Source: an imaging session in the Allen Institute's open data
# Pictures choose which inhibitory cells are active, and how far movement lifts them

This mouse was supposed to lick whenever a picture changed. By the lick record, it answered none of 354 changes and licked once in the hour, while running just over a kilometre. The session therefore shows the inhibitory cells of visual cortex in a highly active animal, almost free of the licking and reward that normally accompany a change.

One might expect inhibition simply to grow when there is something to see. Instead, pictures mostly moved activity from one set of inhibitory cells to another. Two cells in five were held down by pictures and rose as soon as the screen stayed blank, and near the cortical surface these cells were the majority. What raised nearly the whole population together was movement, though much less so when there was nothing to see. Layer 1 also marked each change of picture, and it greeted one of the eight pictures with a second wave of activity that the other seven did not produce.

## The circuit and the experiment

Cortical inhibitory neurons, or interneurons, come in several families. From other work, parvalbumin (PV) cells inhibit the cell bodies of excitatory neurons, and somatostatin (SST) cells inhibit their dendrites. VIP cells mainly inhibit SST cells, which inhibit them in return. Layer 1, the thin outer sheet where long-range feedback arrives, has its own interneurons, including neurogliaform cells that impose slow inhibition on dendritic tips. Which family is active decides which inputs an excitatory cell can respond to.

In this four-month-old female, interneurons of all families made the calcium indicator jGCaMP8s. A microscope followed 595 of them in a column of primary visual cortex 400 µm wide, at eight depths from 48 to 314 µm, about 9.5 times a second. I call the 144 cells at 48 and 80 µm layer 1, judging by depth alone, and the 231 cells at 238–314 µm deep. No cell's family is known.

A natural picture appeared for 0.25 s every 0.75 s, with grey between. After ten or more flashes it changed to another of eight pictures. On 200 occasions a flash was left out. Five minutes of blank screen came before and after this hour, followed by ten showings of a 30-second film. This is a late stage of the training programme, using its second picture set, which the mouse had presumably seen before. Five free drops of water came at the start and none afterwards. Even these drew no recorded lick, so an absent spout or faulty sensor cannot be told from an uninterested mouse.

Activity is given as ΔF/F, the change in fluorescence as a fraction of a cell's baseline. Cell bodies pick up some light from the surrounding mesh of fibres, so for important results I add a strict figure, with that surrounding signal removed in full, which probably removes too much. An ordinary flash raised the average cell by 0.04 (strictly, 0.02), starting within about 50 ms.

## Pictures hold down two interneurons in five

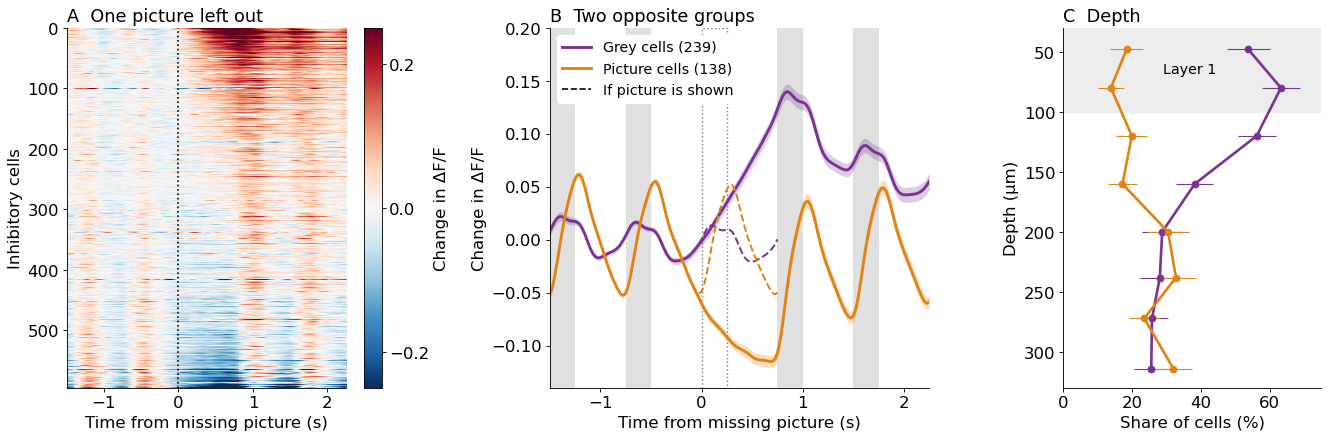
When a flash was left out, the population split (panel A; in B, shaded bars are pictures and the dotted bar is the missing one). In 239 cells, 40% of the total, activity climbed through the gap to 0.11 above its usual level. I call these grey cells. In another 138 cells, 23%, it fell by 0.09. I call these picture cells. The strict figures are 37% and 28%. The two groups are the ends of a continuum, but a cell's place on it was stable: its response to half of the omissions predicted its response to the other half with a correlation of 0.93.

Grey cells made up 59% of layer 1, 42% of the middle depths and 26% of the deep cells. Picture cells ran the other way, from 16% in layer 1 to 29% at depth (panel C).

Grey cells are easy to mistake for cells that pictures excite. In 85% of them (strictly, 38%), activity was higher during a flash than just before it. But they were already climbing when the flash arrived, and the omissions show that they would have climbed further without it. From about 0.13 s after onset, a picture left them lower on average than no picture did. Only 12% were more active during a flash than during a missing one. Across the whole population, 89% of cells rose during flashes, but only 51% rose detectably more than they did without one (strictly, 59% and 34%).

The probable mechanism is inhibition between interneurons. Pictures recruit one group, which suppresses the other, and the suppressed cells recover between flashes. VIP cells are known to ramp up in this way between familiar pictures (Garrett and colleagues, eLife, 2020). VIP and SST cells also prefer opposite ends of the contrast range (Millman and colleagues, eLife, 2020). My guess is that picture cells are largely SST and PV cells and that many grey cells are VIP cells. However, VIP cells are normally a minority in layer 1, so a share of 59% suggests that other superficial families behave in the same way.

## Grey cells need a blank screen, not a broken expectation

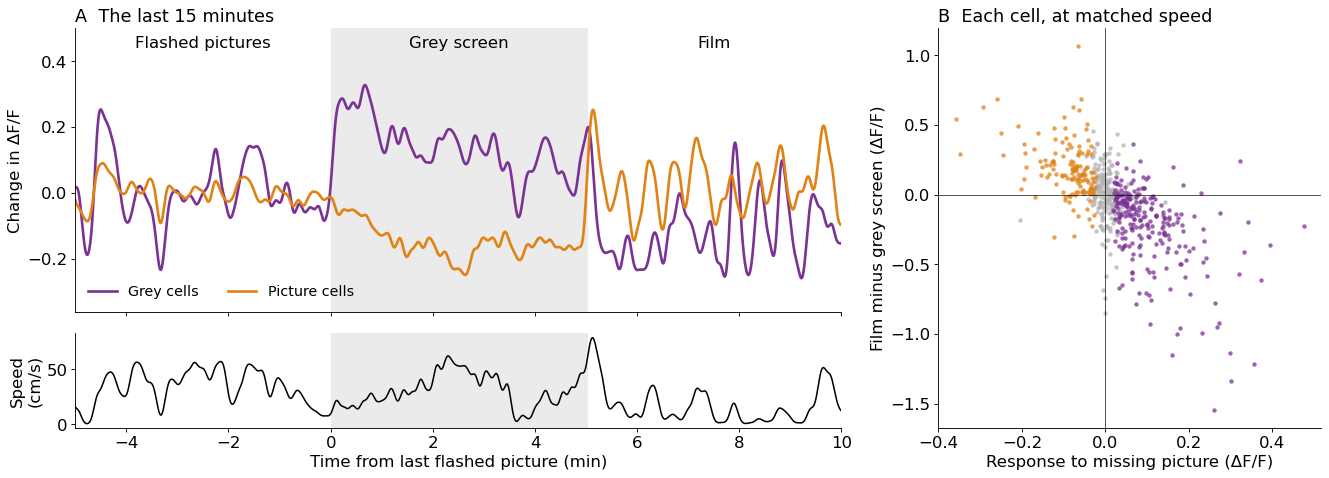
A cell that rises when an expected picture fails to appear looks like a signal of surprise. These cells did the same when there was nothing to expect. After the last flash, grey cells rose and stayed up for five minutes, averaging 0.15 above their level during the pictures at the same running speed. Picture cells sank by 0.15 (panel A). Grey cells were still 0.10 up in the last two minutes. The same preferences were present in the blank period before the first picture of the day, so neither expectation built during the hour nor a slow drift of focus explains them.

The film, which has no blank gaps, reversed the two groups. Relative to the blank screen, grey cells fell by 0.23 and picture cells rose by 0.19. Grey cells in layer 1 fell furthest, by about a third of their baseline fluorescence. A cell's response to one missing flash predicted its response to minutes of film, with a rank correlation of −0.68 (panel B).

These opposite shifts nearly cancelled, except in the first blank minute, when grey cells overshot and lifted the population by 0.15. Over the whole five minutes, the average cell moved up or down by 0.16 from its level during the flashes, while the population mean moved by less than 0.04. Equal fluorescence need not mean equal inhibition, but the main lasting effect of the pictures was to change which cells were active.

The timing of the ramp also argues against surprise. It began about 0.2 s before the picture was due, on ordinary cycles too, and passed the due time without a jump. Its size did not detectably depend on which picture was missing or how often that picture had been repeated. Electrical recordings in this task likewise show cortical firing that ramps without interruption through an omission (Nitzan and Buzsáki, Science Advances, 2025).

Two details leave room for something more. The ramp steepened, from 0.09 per second just before the due time to 0.15 just after. It also grew from 0.08 in the first twenty minutes to 0.12 thereafter. Gradual release from inhibition could explain the first and drifting focus might contribute to the second, but a small learned component cannot be excluded.

## Movement lifts both groups, most when there is something to see

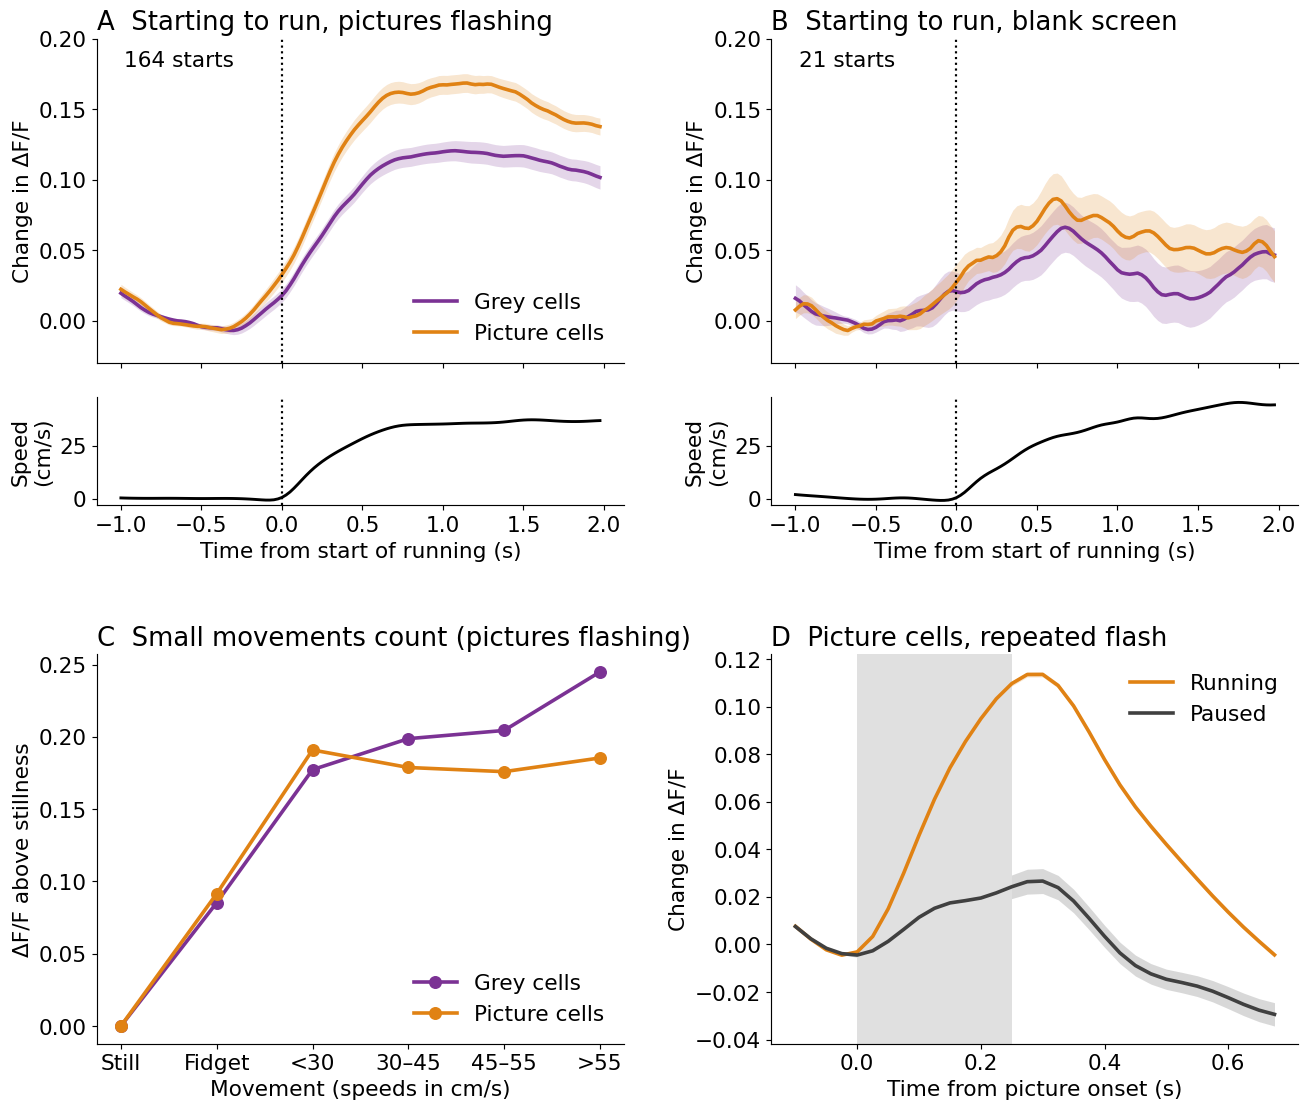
The mouse ran for 76% of the hour, typically at 42 cm/s, in bouts broken by short pauses. When it set off during the pictures, 94% of cells rose and 1% fell (strictly, 78% and 5%). When it stopped, 95% fell. The average rise of 0.14 was more than three times the response to a flash. Grey cells and picture cells, opposed in what they preferred to see, rose together. The rise began about 0.2 s before the wheel turned, though not necessarily before the muscles moved, and roughly a quarter of it was complete by then (panel A).

On a blank screen the lift was much weaker. The 21 starts there reached the same speed but raised the population by only 0.05 (panel B), against 0.13 in the last ten minutes of pictures and 0.15 during the film. In the final blank period, steady running held grey cells 0.09 above stillness and picture cells only 0.03, against 0.20 and 0.18 during the pictures. Much of what movement did to picture cells therefore seems to have been amplification of their visual input.

During the pictures, small movements counted for a lot. Fidgeting on the wheel with almost no forward progress raised the population 0.08 above stillness. Running below 30 cm/s raised it by 0.18, and running above 55 cm/s by only 0.21. Picture cells levelled off at low speed, while grey cells kept climbing gently (panel C).

Single flashes showed the amplification too. Picture cells answered a repeated flash with 0.025 during a pause, against 0.085 for the same picture during running a few seconds away (panel D shows all such flashes), although narrowed eyes during pauses could contribute. The omission ramp of grey cells was halved when the mouse was nearly still, from 0.12 to 0.06, though only 23 omissions fell at such moments.

Movement of the brain under the microscope is an unlikely cause. A shift in focus should brighten some cells and dim others. Yet cells that brightened as the focus drifted over the hour and cells that dimmed were equally likely to rise with running (93% and 95%).

A signal that comes early and nearly saturates at low speed probably reflects arousal or preparation to move, perhaps carried by acetylcholine. Running is known to raise VIP, SST and PV activity together during visual stimulation, and to leave most SST cells unmoved in darkness (Pakan and colleagues, eLife, 2016). In that study, unlike here, a grey screen served as well as a pattern. Some interneuron types prefer quiet rest (Bugeon and colleagues, Nature, 2022), and they were almost invisible here, perhaps because this mouse rarely paused long enough to settle.

## Layer 1 marks a change that the mouse does not report

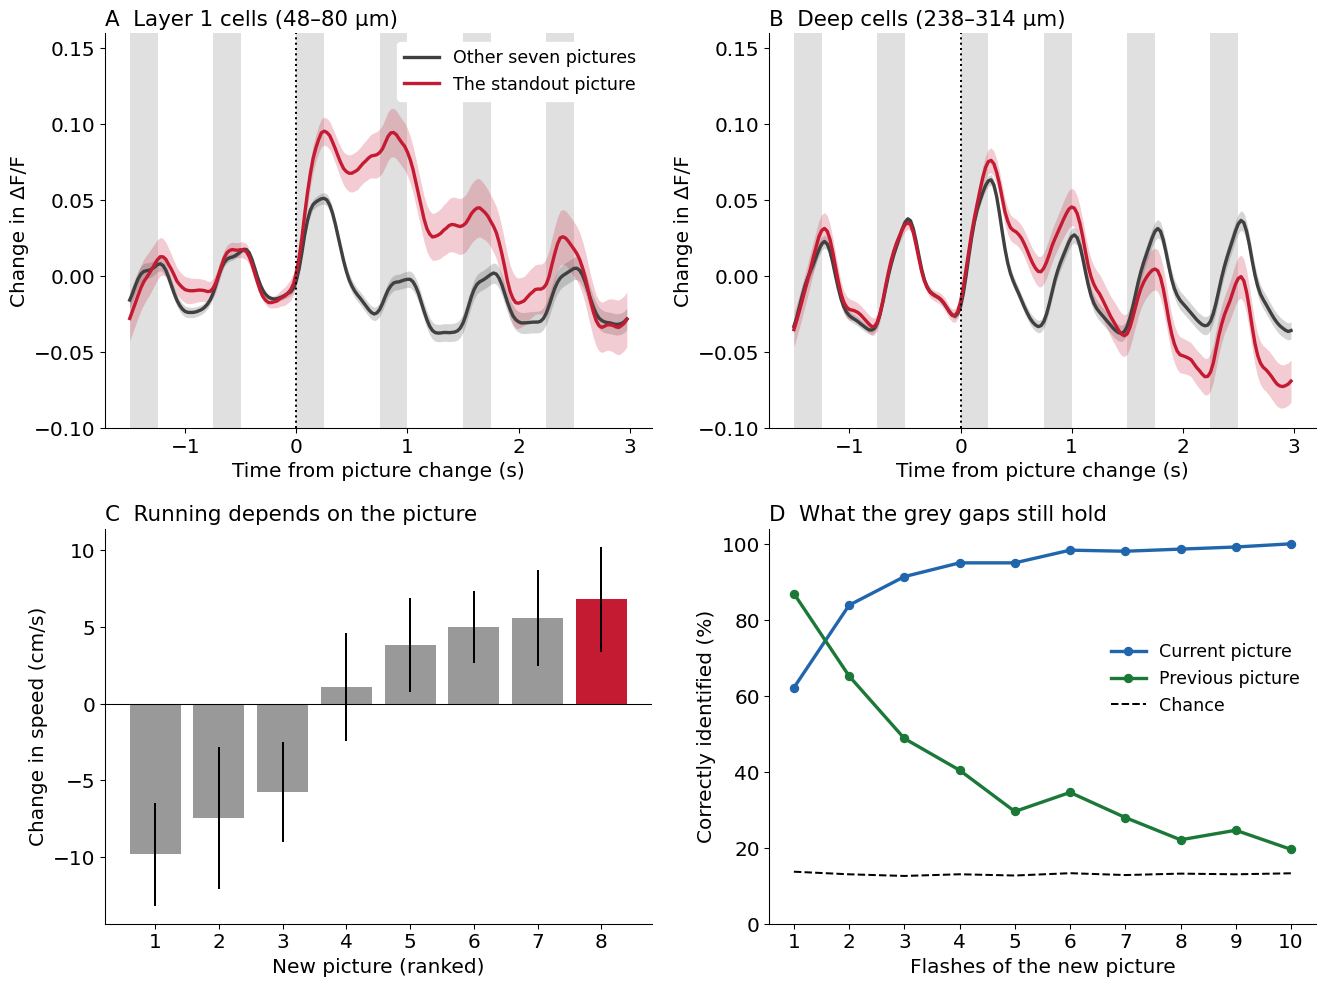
A new picture evoked a larger response than the same picture did once it was repeating in 46% of cells (strictly, 29%), and a smaller one in 1%. The contrast was sharpest in layer 1, where the response doubled from 0.029 to 0.062. In deep cells it grew from 0.050 to 0.072. Panels A and B show the time course. Some 63% of layer 1 cells were enhanced, against about 40% below, although the very deepest level, at 314 µm, also reached 60%.

Within layer 1, marking changes and filling gaps were partly separate jobs. Changes enhanced 49% of its grey cells but 81% of its other cells.

The enhancement in layer 1 was clear for seven of the eight pictures, lasted through the hour, and was present during uninterrupted running. It lasted for one flash only. The second flash gave a smaller response than usual, and the third was back at the steady level. Since no water came and almost no licks were recorded, the signal needs no reward and apparently no report.

The simplest mechanism is adaptation: inputs used by one picture weaken quickly, and a new picture arrives through rested ones. In keeping with this, deep cells answered the old picture after an omission as strongly as they answered a new one (0.073 against 0.072), although a shifting baseline makes that comparison rough. Nothing here requires a dedicated change detector.

## One picture sets off a second wave

For seven of the pictures, the layer 1 response to a change was over within half a second. For the eighth, the first response was larger, and activity dipped only slightly before climbing again through the grey gap (red in panel A). Fluorescence crested at about 0.9 s, during the next flash, but firing estimated from it had its second peak near 0.6 s, while the screen was still grey. Between 0.55 and 1.1 s, layer 1 stood 0.08 above its earlier level, against −0.01 for the other pictures. This picture raised late activity above that of the others in 64% of layer 1 cells and 28% of deep cells (strictly, 49% and 21%).

I noticed this effect without having predicted it, but it was similar in size in the first and last 21 arrivals of the picture. It was also not simply a favourite picture. Once it was repeating, it held layer 1 at a middling level, and its return after an omission produced no extra wave. It had to replace another picture, and which one seemed to matter: the wave was 0.20 on the six arrivals after one particular picture and 0.06 after the rest.

The mouse's running distinguished the pictures too. On average a change did nothing to speed, but the effect depended on which picture arrived, from a slowing of 10 cm/s to a quickening of 7 cm/s (panel C; p < 0.001 against shuffled picture labels). The order of the pictures was only moderately consistent between the two half-hours. Still, the animal that reported nothing was affected by what it saw.

The standout picture sped the mouse up most, but running does not explain the wave. On 19 arrivals when the mouse ran throughout, with no average change in speed, the wave was still 0.07. Its lateness and its concentration in layer 1 suggest feedback from other areas or a brief burst of arousal, though a response to the picture's disappearance is also possible. In auditory cortex, responses of layer 1 interneurons track learned significance (Abs and colleagues, Neuron, 2018). That this picture was somehow salient to this mouse is only a guess, since neither the picture itself nor the pupil could be examined.

## The previous picture lingers, mostly as calcium

Although pictures changed the population mean little, each imposed its own pattern across the cells. The size of the flash response depended on the picture in 55% of cells (strictly, 46%). The pattern outlasted the flash. From the sixth flash on, activity in the grey gap identified the current picture at least 98% of the time, on trials not used to learn the patterns.

In the fluorescence, a new pattern replaced the old one slowly (panel D). In the gap after the first flash of a new picture, the cells identified the previous picture better than the current one, 87% against 62%. The previous picture could still be identified 49% of the time after three flashes, and 20% after ten, some seven seconds later. Chance was 13%, and differences in running did not account for the result. Picture cells settled into a new pattern with a time constant of 1.0 s, and grey cells with one of 2.0 s.

Most of this is probably slow clearance of calcium rather than memory in the cells' firing. The after-effect of a single omission faded at much the same rates, about 1.0 s in picture cells and 1.7 s in grey cells. Firing estimated from the fluorescence, with the slow decay taken out, switched almost at once: in the first gap it identified the current picture 72% of the time and the previous one only 22%. Adaptation specific to the old picture may supply that remainder. What the session establishes is that calcium in these interneurons reflects several seconds of visual history.

## Hardly any cell is indifferent

Only 39 cells showed no average response to a repeated flash (strictly, about one cell in five), and 24 of those 39 were grey cells, revealed when a flash was missing. The film drove a repeatable time course in 92% of cells. Just one of the 595 responded to none of the flashes, picture identities, changes, omissions or film. By the strict measure there were about a dozen.

Interneurons are known to pool input from many excitatory neighbours and from each other, which would leave few of them untouched by a large picture. A wholly silent cell might have been too dim to find, however, so these counts apply to visible cells.

## What the session suggests

In this mouse, two influences on inhibition worked through each other. The screen decided the balance between a mostly superficial group that prefers blankness and a somewhat deeper group that prefers pictures. Movement raised both groups and enlarged their opposite responses while pictures were showing, but steady running did little for picture cells when the screen was blank. If the guessed cell identities are right, each flash briefly shifts the circuit from inhibition of other interneurons and of layer 1 dendrites towards SST and PV inhibition of excitatory cells, and each gap shifts it back.

That last step is an inference. No excitatory cells or connections were recorded, arousal could not be separated from movement, and the focus drifted by 8 to 17 µm. This is one column in one animal on one day, so it cannot show how the same cells behave when the mouse is working for water.

